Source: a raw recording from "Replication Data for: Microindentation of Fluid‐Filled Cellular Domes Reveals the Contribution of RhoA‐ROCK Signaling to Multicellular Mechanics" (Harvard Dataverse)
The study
The authors indent fluid-filled domes, places where a living cultured cell monolayer lifts off the dish, with a micro-tensiometer to probe RhoA-ROCK control of multicellular mechanics. Cell type and species are not stated; a lab sheet suggests iPSC-derived choroid-plexus-like epithelium (inferred).

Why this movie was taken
It belongs to a permeability assay with 4 kDa dextran in which the same nine fields were recorded twice at '0hr' and twice at '2hr' of Rho activation, with no untreated time-matched control. This is field 4, third of its four recordings, labelled '2hr' (Rho Activator II, inferred; dose unknown), begun 160 min after the first baseline began. Top view, one confocal plane, 4x/0.2 NA, 3.04 µm/pixel, field 3.1 mm wide. Grey is 488 nm-excited fluorescence, inferred to be dextran; darker areas then have less dye in the optical section. There is no recorded cell label, domes are not annotated, and the bright specks are unidentified. Seven frames, 86 s apart, 0 to 518 s. Times of dextran and drug addition are not recorded; no stimulus is recorded during the movie. Contrast is fixed within the movie, with the brightest specks clipped, so brightness cannot be compared between movies.

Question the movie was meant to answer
How is the dextran signal distributed across the monolayer at nominally 2 h of Rho activator, and does it change over about 9 min?

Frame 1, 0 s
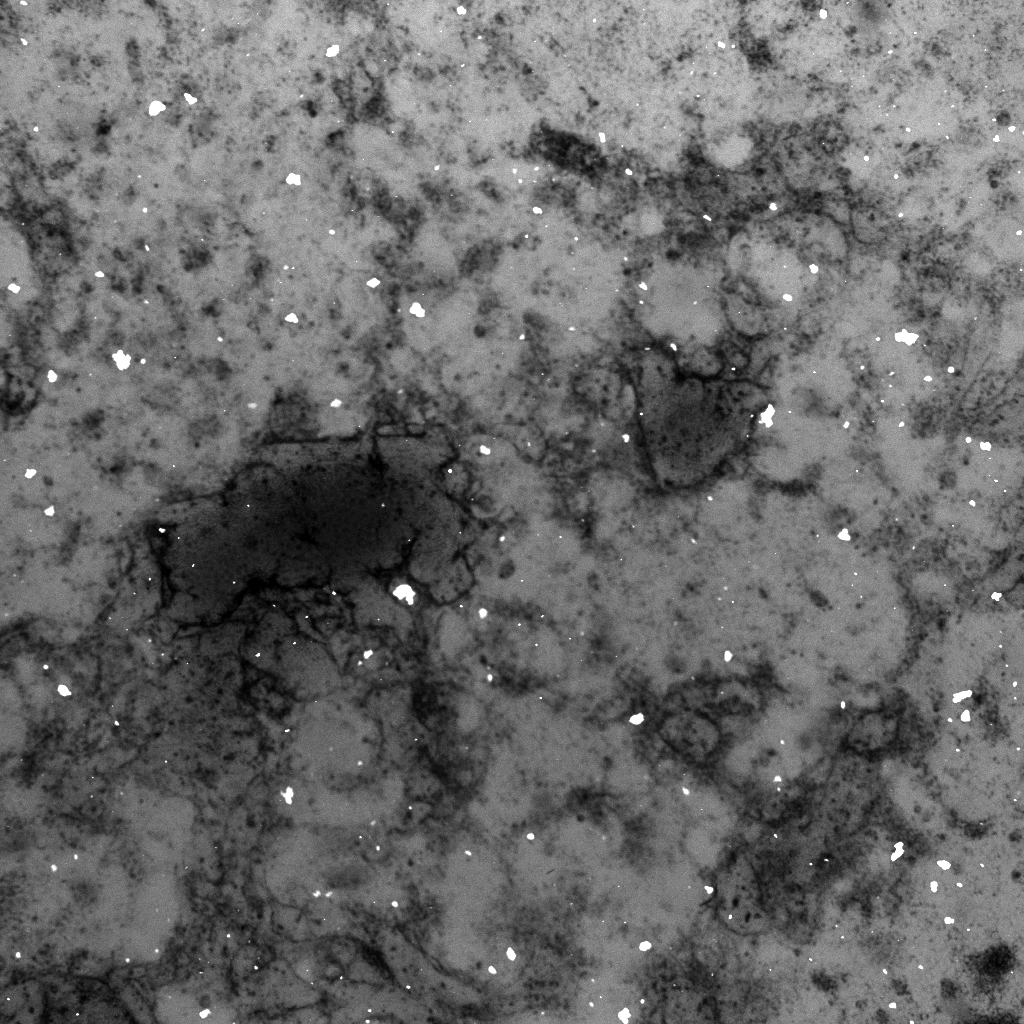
The system is a cultured epithelial sheet, possibly choroid-plexus-like. In dome-forming epithelia generally, cells pump ions from the apical to the basal side, water follows, and tight junctions keep the fluid trapped beneath the sheet, so poorly attached patches lift into domes (PMC10690596). Choroid plexus is unusual: its sodium pump sits on the luminal side, where it drives fluid outward (PMC3842056), so if the identity is right, how these domes fill is an open question. RhoA, acting through ROCK, drives actomyosin contraction. This tenses the sheet and, if strong enough, can strain its junctions. The 4 kDa dextran tests that seal: cells largely exclude it, and it should reach a closed dome mainly through leaky junctions or breaks.

At nominally 2 h of activator, dye occupies most of the optical section, but unevenly. Cells or cell-rich folds probably form the dark granules, strands and mottled bands by displacing dye, and they surround smoother, dye-rich rounded areas. Two compartments hold less dye: one about 0.9 mm long, darkest toward its middle, and a smaller one about 0.35 mm across. Their sharp, creased dark rims suggest folded or steep epithelial walls, so they may be domes that still exclude dextran, though thick tissue crossing the section could look similar. The dye-rich rounded areas could be leaky domes or simply medium over low-lying cells. One frame shows this distribution, but not leak rate or any drug effect.

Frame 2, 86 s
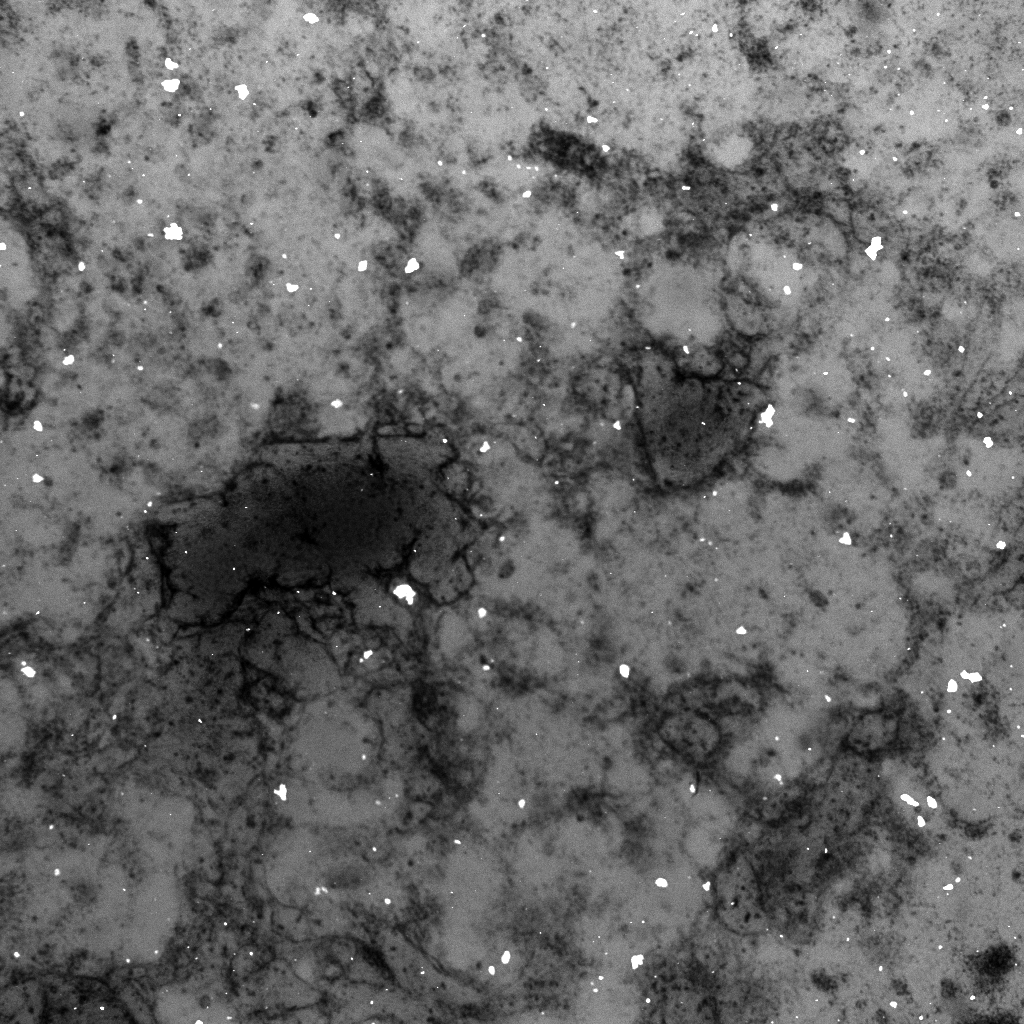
The sheet held its shape, and its dye-poor compartments kept their contrast. Both domelike compartments remain dark behind the same creased rims, with no visible widening, collapse or dye front, and the surrounding folds and dye-rich areas match the first frame. A 4 kDa dextran should diffuse roughly 150 µm in 86 s (estimated), so a wide opening would probably soften these edges. Their persistence favours a barrier or solid tissue in the section; a slow leak would still be missed.

What moved is the fluid. Most bright aggregates shifted together, nearly all with a shared direction, typically by about 100 µm (1.2 µm/s), and a trio near the lower-right folds by about 200 µm over unmoved tissue. They are probably debris drifting in the medium, which would also help mix dextran above the cells. A dark sliver about 80 µm long went the same way: it left the granular patch and now lies below the ring-shaped fold, about 380 µm on if it is the same piece. At over 4 µm/s it is probably loose debris or a shed scrap of cells, so not every dark feature belongs to the fixed sheet. Other aggregates stayed put, notably beside each compartment's rim, probably stuck to cells. No contraction is visible, though ROCK-driven tension could be steady or balanced.

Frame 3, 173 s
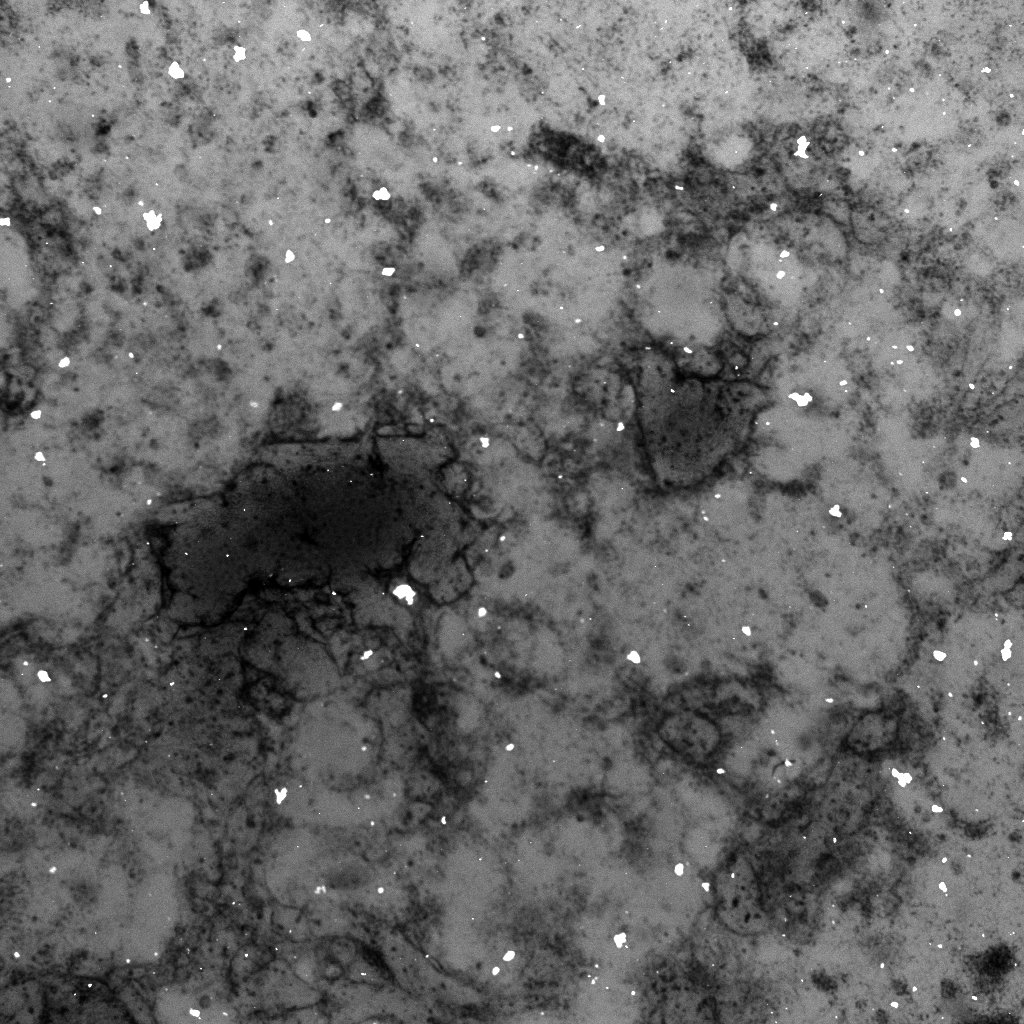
The sheet still holds its dye distribution. Both compartments stay dark behind unmoved rims, and neighbouring folds and granules keep their positions, so neither dome collapse nor ROCK-driven contraction shows at this resolution. Over the 173 s so far, free 4 kDa dextran should spread roughly 210 µm (estimated), enough to reach the middle of the smaller compartment from its rim. That it remains dark makes a wide opening less likely, but not a slow leak through junctions, and solid tissue in the section is still possible.

The large clump beside the smaller compartment now appears about 115 µm away and reoriented, if it is the same one, so it had only lodged there and was not firmly stuck to cells. The rim it partly hid shows no gap or dye plume. The clump beside the larger compartment has stayed put and may be attached. The medium keeps drifting the same overall way, but more slowly (typically about 65 µm in this interval) and with more scatter between neighbours, as expected if local eddies ride on a common flow. The dark sliver, now bent into an arc, lies about 245 µm farther on, carried across the ring-shaped fold's outer side rather than crawling.

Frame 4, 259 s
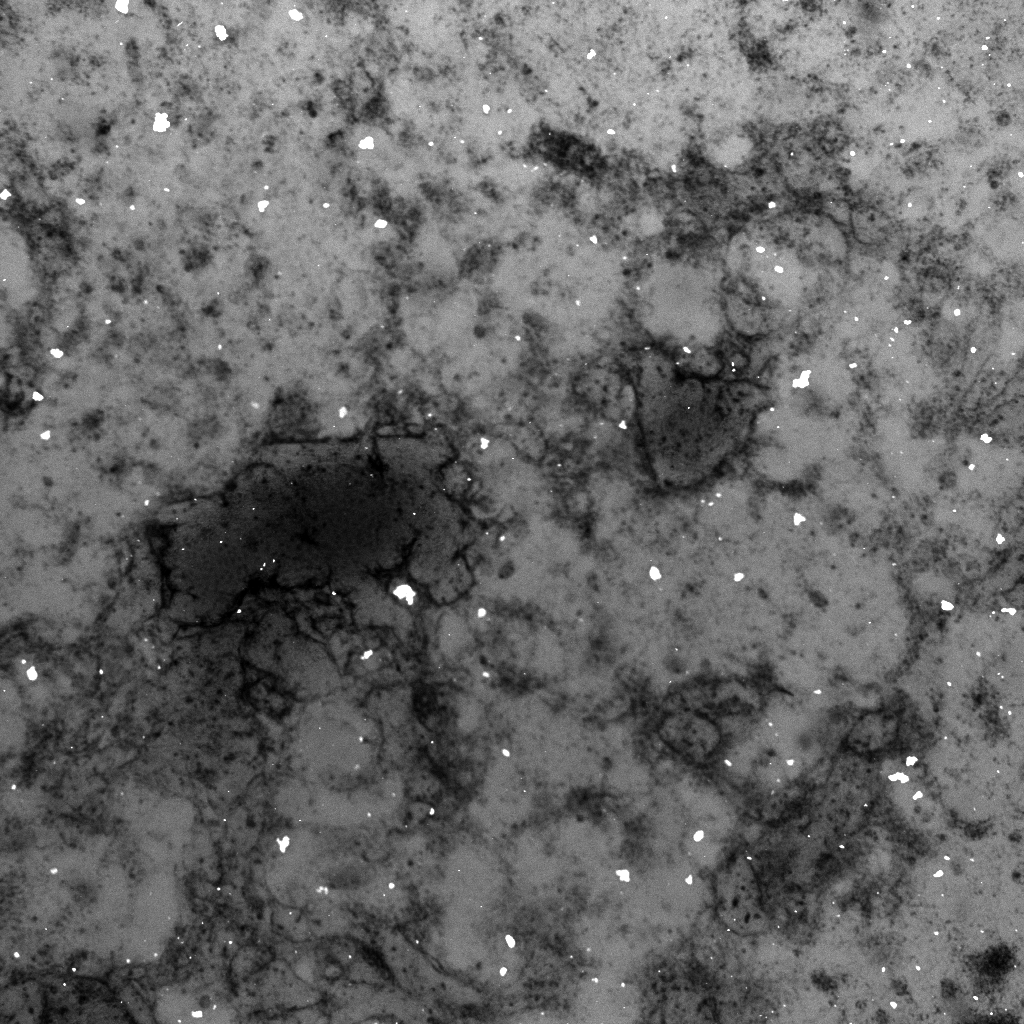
The sheet keeps its dye compartments and its shape. Both dye-poor compartments stay dark behind their creased rims, so neither dome collapse nor visible contraction accompanies the nominal Rho activation. By 259 s free 4 kDa dextran should spread about 260 µm (estimated), enough to cross from rim to middle along the larger compartment's short axis. Yet its shading, darkest toward the centre, has barely changed: the core has gained only about 4% in signal, and the folded tissue along its lower side has lost about 3%, little more than the variation elsewhere in the field. So persistent a gradient probably reflects the shape of the tissue, such as a curved dome roof with varying medium above it in a thick optical section, rather than free diffusion inward.

Small specks appear at new positions within that compartment's outline. They probably drift in medium above the roof, though particles inside cannot be ruled out. Aggregates still drift mostly the same overall way, but from about 40 to 150 µm or more in this interval, so the flow is sheared. The sliver rode about 230 µm to the tip of the folds above the ring, where it now looks like part of the tissue. The clump beside the larger compartment still has not moved, supporting attachment.

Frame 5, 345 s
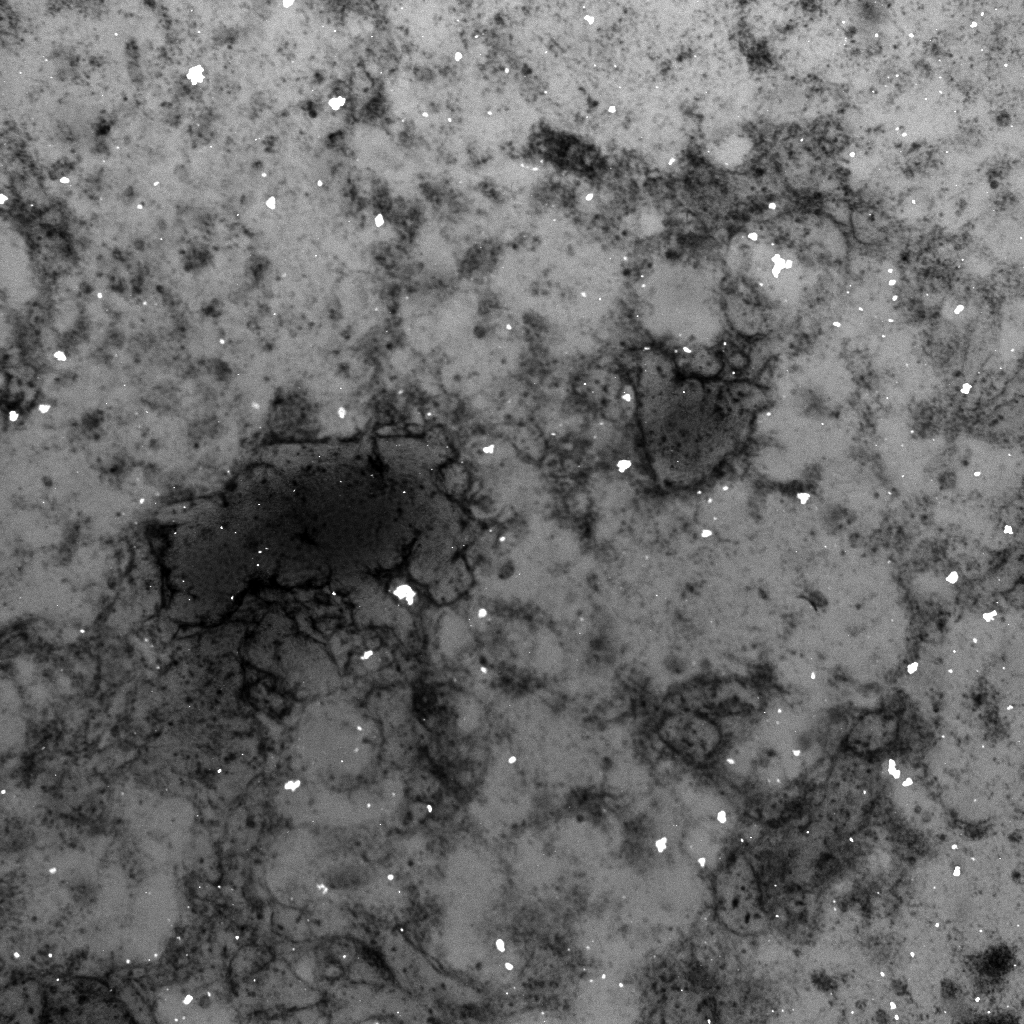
The larger compartment now begins to change, slowly. Its outline and creases hold at 345 s, but its dark core has gained about 7% in dextran signal since the start relative to the field, while the folded tissue along its lower side has lost about 4%. Dye-rich areas elsewhere stay within about 1%. Opposite changes in neighbours suggest slow reshaping: probably the roof settles and lets more dyed medium into the section while the adjoining tissue rises or thickens. Slow dye entry could add to the core's gain, and a small focus drift cannot be excluded. A wide breach should have dimmed the contrast far more by now, so a lasting barrier or solid tissue remains the better reading, and no sudden shortening points to ROCK-driven contraction.

The loose sliver has left the folds above the ring and now lies curved against a dark oval patch about 285 µm away, a drift of about 3.3 µm/s if it is the same piece. The fold it left shows no new gap, so this is passing debris or a shed scrap of cells, not evidence of tearing.

Most aggregates keep drifting the same overall way at unequal speeds, while a few beside the larger compartment stay put, probably caught on its folds.

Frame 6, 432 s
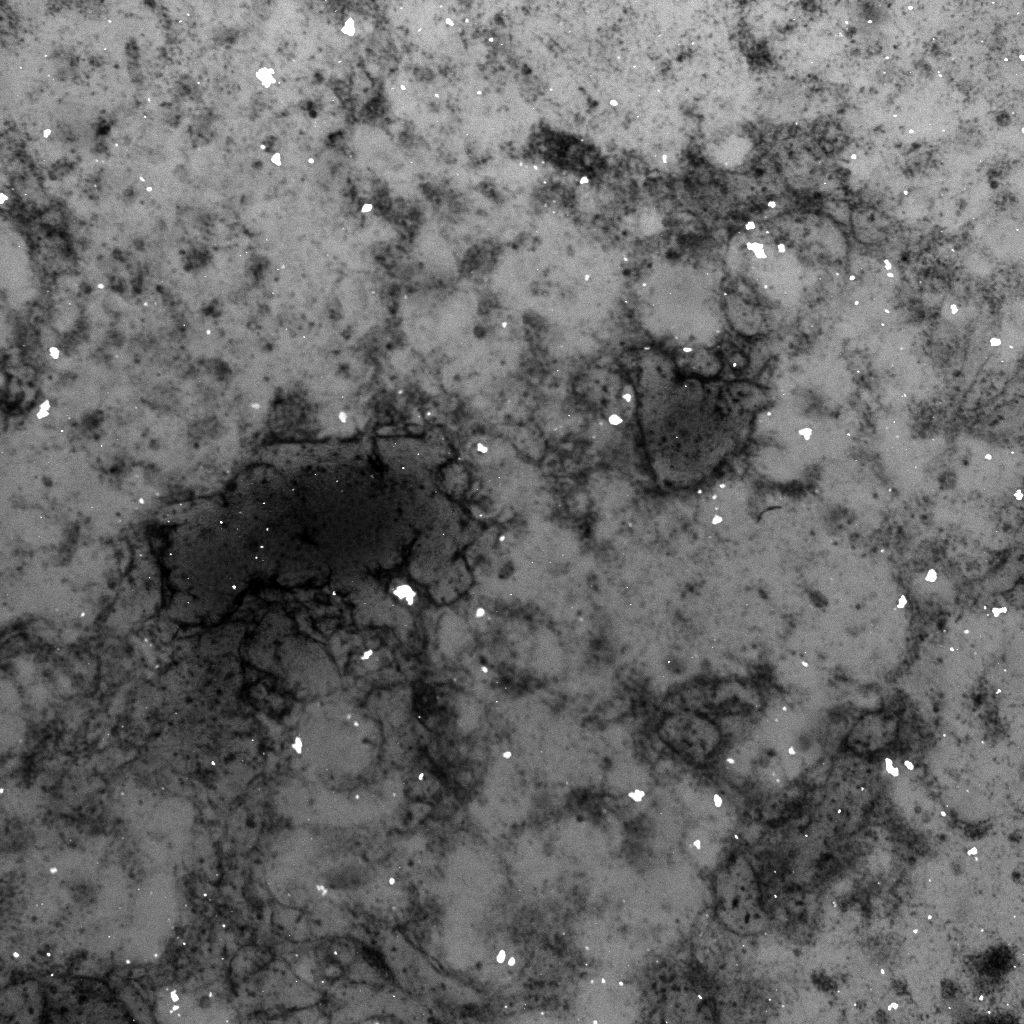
The larger compartment keeps its slow change: at 432 s its core is about 8% above its starting signal and the folded tissue along its lower side about 5% below, with no dye plume or collapse. The paired change still fits a roof settling as neighbouring tissue lifts or thickens, more than a front of dye crossing the rim. The smaller compartment stays the same within the field's variation. Whatever tension ROCK is generating, it produces no visible contraction at this resolution, and a slow leak remains possible.

The curved dark sliver has now left the oval patch, and a matching sliver lies roughly 300 µm away, toward the smaller compartment. At about 3.5 µm/s, this is again far too fast for epithelial crawling. A nearby aggregate beyond that compartment appears to have moved broadly the same way by roughly 190 µm, as did most aggregates in the field, so flow in the medium probably carried both. This strengthens the reading of loose debris or a shed cell scrap. The oval stayed in place and kept its shape, so it is a separate, probably attached, cell cluster or fold, and the sliver only passed over it.

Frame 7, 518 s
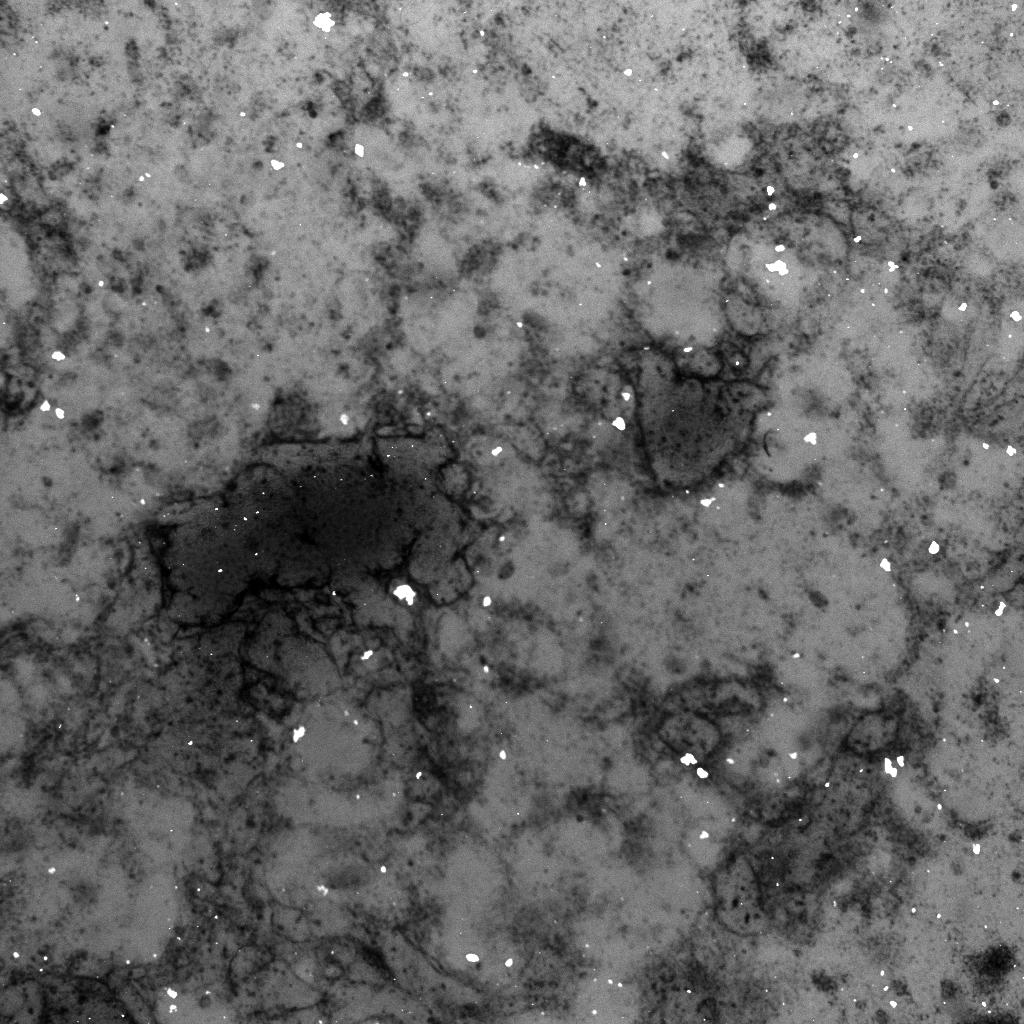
The sheet ends the movie intact but slightly altered. Both dye-poor compartments stay dark behind their rims at 518 s, without collapse or visible contraction. The larger one's core, however, is now about 10% above its starting signal, and the folded tissue along its lower side about 5% below. The gain spreads across the core rather than advancing from the rim, and part of the straight rim has crept about 2 µm inward, both consistent with a roof settling slowly; dye seeping in or slight focus drift could contribute. Free 4 kDa dextran should spread roughly 370 µm in that time (estimated), yet the core has closed only about 2% of its difference from a nearby dye-rich area, so a wide breach is unlikely and any leak must be slow, unless this is solid tissue. Dye-rich areas could have filled earlier, so their steadiness does not show an intact seal. Without a time-matched untreated control, none of this isolates Rho's effect.

The loose sliver turned and drifted about 200 µm to the smaller compartment's outer side, leaving the rim intact. Two aggregates converged beside the ring-shaped fold, one moving about 190 µm and the other about 95 µm, if correctly matched. Such unequal speeds suggest sheared flow in the medium, not movement of the sheet.

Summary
In dome-forming epithelia, ion pumping draws water beneath the sheet, tight junctions trap it, and weakly attached patches rise (PMC10690596). RhoA, through ROCK, tenses actomyosin and can strain those junctions. Here, at nominally 2 h of activator, two dye-poor compartments, about 0.9 and 0.35 mm across, kept their creased rims and stayed dark from 0 to 518 s. No collapse, tearing, contraction or inward dye front was visible. They may be closed domes, but thick tissue displacing dye could look similar. The larger one did change slowly: its core gained about 10% in signal while the folded tissue along its lower side lost about 5%, and part of its straight rim crept about 2 µm inward. That pairing suggests a roof settling as its neighbour lifts, with slow dye entry or focus drift as alternatives. Dye-rich areas stayed steady.

The medium moved much more. Aggregates drifted mostly one way throughout, typically by 65-105 µm between frames, with unequal speeds and local scatter. A dark, dye-excluding sliver travelled over unmoved tissue from the first frame to the last, at 2-4.5 µm/s if correctly matched. This is probably debris or a cell scrap carried by flow, not cell migration.

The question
This movie answers partly. Dextran is uneven: high in smooth rounded areas, lower in granular and folded tissue, and lowest in two sharply bounded compartments (0 s). That pattern is largely stable through 518 s, with a slow brightening of the larger compartment's core that is clear from 345 s. A wide opening is unlikely, since free dye should spread about 370 µm in that time (estimated), yet the core closed only about 2% of its difference from a nearby dye-rich area; at that pace, equalising would take roughly 7 h. Slow leak remains possible, and dye-rich areas could be leaky domes or simply medium over low cells. The first 0 h recording of this field already shows the same two dark compartments amid bright medium, and both brighten there by about 5% over 9 min, so slow brightening is not peculiar to the Rho-labelled run. Without depth, addition times or a time-matched untreated control, the movie cannot show whether Rho activation changed permeability.

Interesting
1. The larger compartment's core brightens while adjoining folded tissue dims. The darkest compartments in two other fields at 2 h also brighten, by 10-17%, with dimmer patches nearby. Fluid may shift between connected spaces as roofs settle (moderate to low confidence; focus drift or dye entry could contribute). Repeated confocal stacks with a membrane marker, plus dye calibration, would separate height from dye.

2. The larger compartment has a nearly straight crease, about 0.3 mm long, or 0.5 mm with its aligned continuation, along one side and branched folds opposite. It was already straight at the first 0 h recording, so the activator did not create it. Uneven adhesion or a substrate feature could explain it (low confidence). Imaging the bare substrate and staining actin and phospho-myosin would distinguish these.

3. Small specks appear within the larger compartment's outline, rising from 7 to 16, within the range in similar areas elsewhere, but none of roughly 40-50 large aggregates lies there in any frame, where about one per frame would be expected by area. A raised roof might shed or divert them (low confidence, since the same aggregates recur between frames). Tracking added beads of known sizes in three dimensions would test this, and would show whether any specks lie beneath the sheet.

